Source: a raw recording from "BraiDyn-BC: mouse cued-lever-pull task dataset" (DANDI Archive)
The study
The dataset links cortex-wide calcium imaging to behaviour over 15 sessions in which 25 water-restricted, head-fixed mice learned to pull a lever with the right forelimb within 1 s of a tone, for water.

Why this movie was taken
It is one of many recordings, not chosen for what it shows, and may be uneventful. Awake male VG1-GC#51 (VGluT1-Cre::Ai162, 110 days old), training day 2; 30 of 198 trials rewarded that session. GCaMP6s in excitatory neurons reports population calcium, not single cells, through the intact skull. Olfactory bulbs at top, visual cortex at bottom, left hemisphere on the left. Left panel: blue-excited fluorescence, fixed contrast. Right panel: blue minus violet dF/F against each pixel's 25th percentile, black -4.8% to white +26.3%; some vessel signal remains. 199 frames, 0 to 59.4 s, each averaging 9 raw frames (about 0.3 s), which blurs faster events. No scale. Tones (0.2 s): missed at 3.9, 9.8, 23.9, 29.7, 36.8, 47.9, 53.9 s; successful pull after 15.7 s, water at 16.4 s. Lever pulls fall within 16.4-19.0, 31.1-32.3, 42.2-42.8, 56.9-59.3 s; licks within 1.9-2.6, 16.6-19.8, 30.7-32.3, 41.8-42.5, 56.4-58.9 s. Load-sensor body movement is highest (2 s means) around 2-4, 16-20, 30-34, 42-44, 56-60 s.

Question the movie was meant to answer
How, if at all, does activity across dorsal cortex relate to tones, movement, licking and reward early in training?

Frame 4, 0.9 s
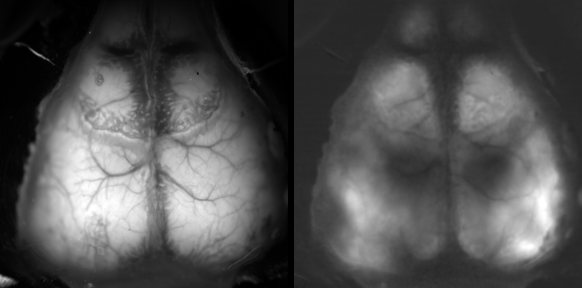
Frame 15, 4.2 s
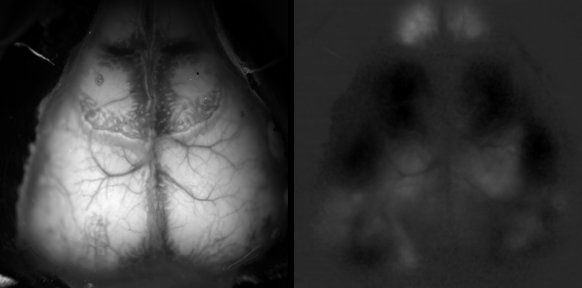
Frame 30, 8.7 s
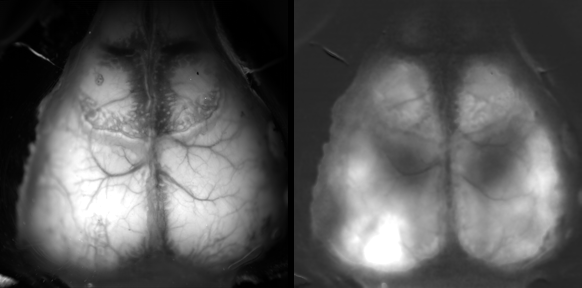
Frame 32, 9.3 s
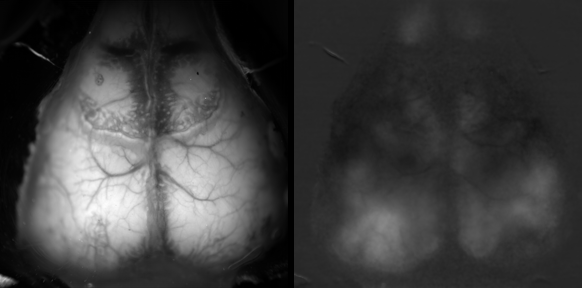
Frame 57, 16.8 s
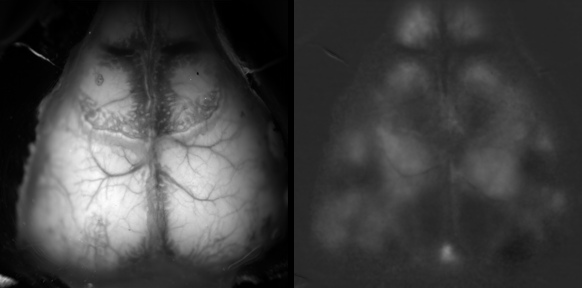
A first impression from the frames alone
A broad surge starts within about a second before every one of the five movement bouts, with or without a recent tone. Seen: surges at 0.9, 15.6, 30.3, 41.4 and 55.5-56.1 s come before licking or pulling, and limb cortex then takes over. At 41.4 s the last tone was 4.6 s earlier. At 55.8-56.1 s limb cortex is already filling in before the first lick. Inference: the surge may be an arousal or movement-initiation signal, or may reflect face and posture movements that start before the sensors register anything. The window was chosen afterwards, many surges lead to no bout, and the earlier check found no excess on day 5.

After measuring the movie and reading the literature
Cortex-wide flashes: no repeatable lead before movement
In this one-minute recording a brief cortex-wide brightening came just before all five bouts of licking or lever pulling, but eight more came with no bout after them, and in five other recordings such a lead occurred no more often than chance (15 of 46 bouts, 15.2 expected).

Against the claim first: the lead does not repeat. When a surge must be over before the first lick or pull, 15 of 46 bouts in five other movies have one in the preceding 1.2 s, and 15.2 are expected from quiet times (p=0.60); for bouts without a recent tone, 8 of 30 against 9.8. The tests that would settle cause, face and body video at 100 Hz, fine load-sensor traces and whole sessions, could not be run. A change with training day cannot be tested on six single minutes.

In the movie itself the observation stands. A brightening of nearly all of dorsal cortex starts 0.4-1.0 s before 5 of 5 bouts, 4 of 5 at stricter thresholds, 2 of 5 within 0.75 s, and 5 of 6 if the restart at 58.5 s counts. Random quiet times give p=0.001-0.002, but the pattern was chosen on these data. Eight of 13 surges lead to no bout and are no smaller. Three bouts have no tone within 1.5 s in the clip, one of them near the clip's start.

The surges are not made by the display. Almost every brain pixel rises, the uncorrected blue image rises, and the surround stays flat. Averaging nine raw frames blurs onsets by 0.3 s, so a surge in the frame that contains the bout could pass as a lead; that is how a looser window gave 24 of 46 against 18.3 (p=0.026), including an excess on day 15 of the same mouse (5 of 11, p=0.010). That excess vanished once straddling frames were excluded (3 of 11, p=0.11).

Limb cortex then rises 8-19% after the five pre-bout surges, but that comparison is partly circular, and in three of the five it rises together with the rest.

Cause is untested. Objects outside the brain shift in surge frames (p=0.001), which hints at a movement starting with the surge. However, that measure comes from blue-image alignment, performed poorly in its own control, does not track load, and fails in the mouse's two other movies. The source paper reports that forepaws and nose move before lever-pull onset in an example session, so a late sensor is plausible.

The nearest opened paper, PMC9671502, already describes cortex-wide activity preceding self-initiated pulls, and PMC8285666 ascribes widespread pre-lick activity largely to preparatory movements. I read this as frequent quiet-state surges that happened to precede five bouts, perhaps with early movement mixed in; nothing new remains that repeats.

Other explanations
(a) A true arousal or initiation signal before all movement: 0.1. For: 5/5 here (p=0.001-0.002, post hoc), low load before 41.4 and 55.5 s. Against: 8/13 surges without a bout, 15/46 vs 15.2 elsewhere. A session- or mouse-specific lead (this mouse, day 2) is not excluded by one minute. (b) Tone-evoked surges: a contributor, not the whole; a surge starts within 1 s after 3/8 tones here (1.75 expected, p=0.25); 4/5 and 4/5 in two other mice (p=0.03, 0.045), three others not significant. (c) Epileptiform events known in some GCaMP6 lines: 0.05; maps differ between surges (mean correlation 0.36-0.54) and the authors report none, but 0.3 s frames cannot measure event width. (d) Motion, haemodynamic or processing artefact: under 0.05; the raw panel rises too, shifts are at most 0.13 px.

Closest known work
Nearest: PMC9671502 (opened, passages): widefield activity predicts self-initiated lever pulls seconds ahead, limb cortex most informative. Same: cortex-wide change before pulls. Differs: slow stereotyped averages in uncued mice, not abrupt single events. PMC8285666 (opened, passages): widespread pre-lick activity, largely ascribed to preparatory movements; cued delay task, expert mice. PMC12871110 (opened, passages): cortical motifs in the second before spontaneous forepaw movement, Shank3 mice. PMC7332290 (opened, passages): hindlimb movement contributes to pre-cue activity. PMC5604087 (opened, passages): epileptiform events. PMC13326863 (abstract in search only): whisking with subtle body twitches. Nothing remains as a new result once the lead fails to repeat.

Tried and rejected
Difference of pixels outside the brain as a movement proxy: contaminated by scattered fluorescence. Phase correlation failed on an argument; replaced by a least-squares shift whose injected-shift control (0.2 px x, 0.1 px y) returned 0.09 and 0.23, so it is unreliable in size and only suggests movement. The looser bout window counts surges straddling bout onset; replaced by a strict window. Circular shift ignores that surges and pre-bout windows both fall in quiet time; a quiet-time null was added, which treats bouts as independent. No correction was made for the several thresholds; all are reported.

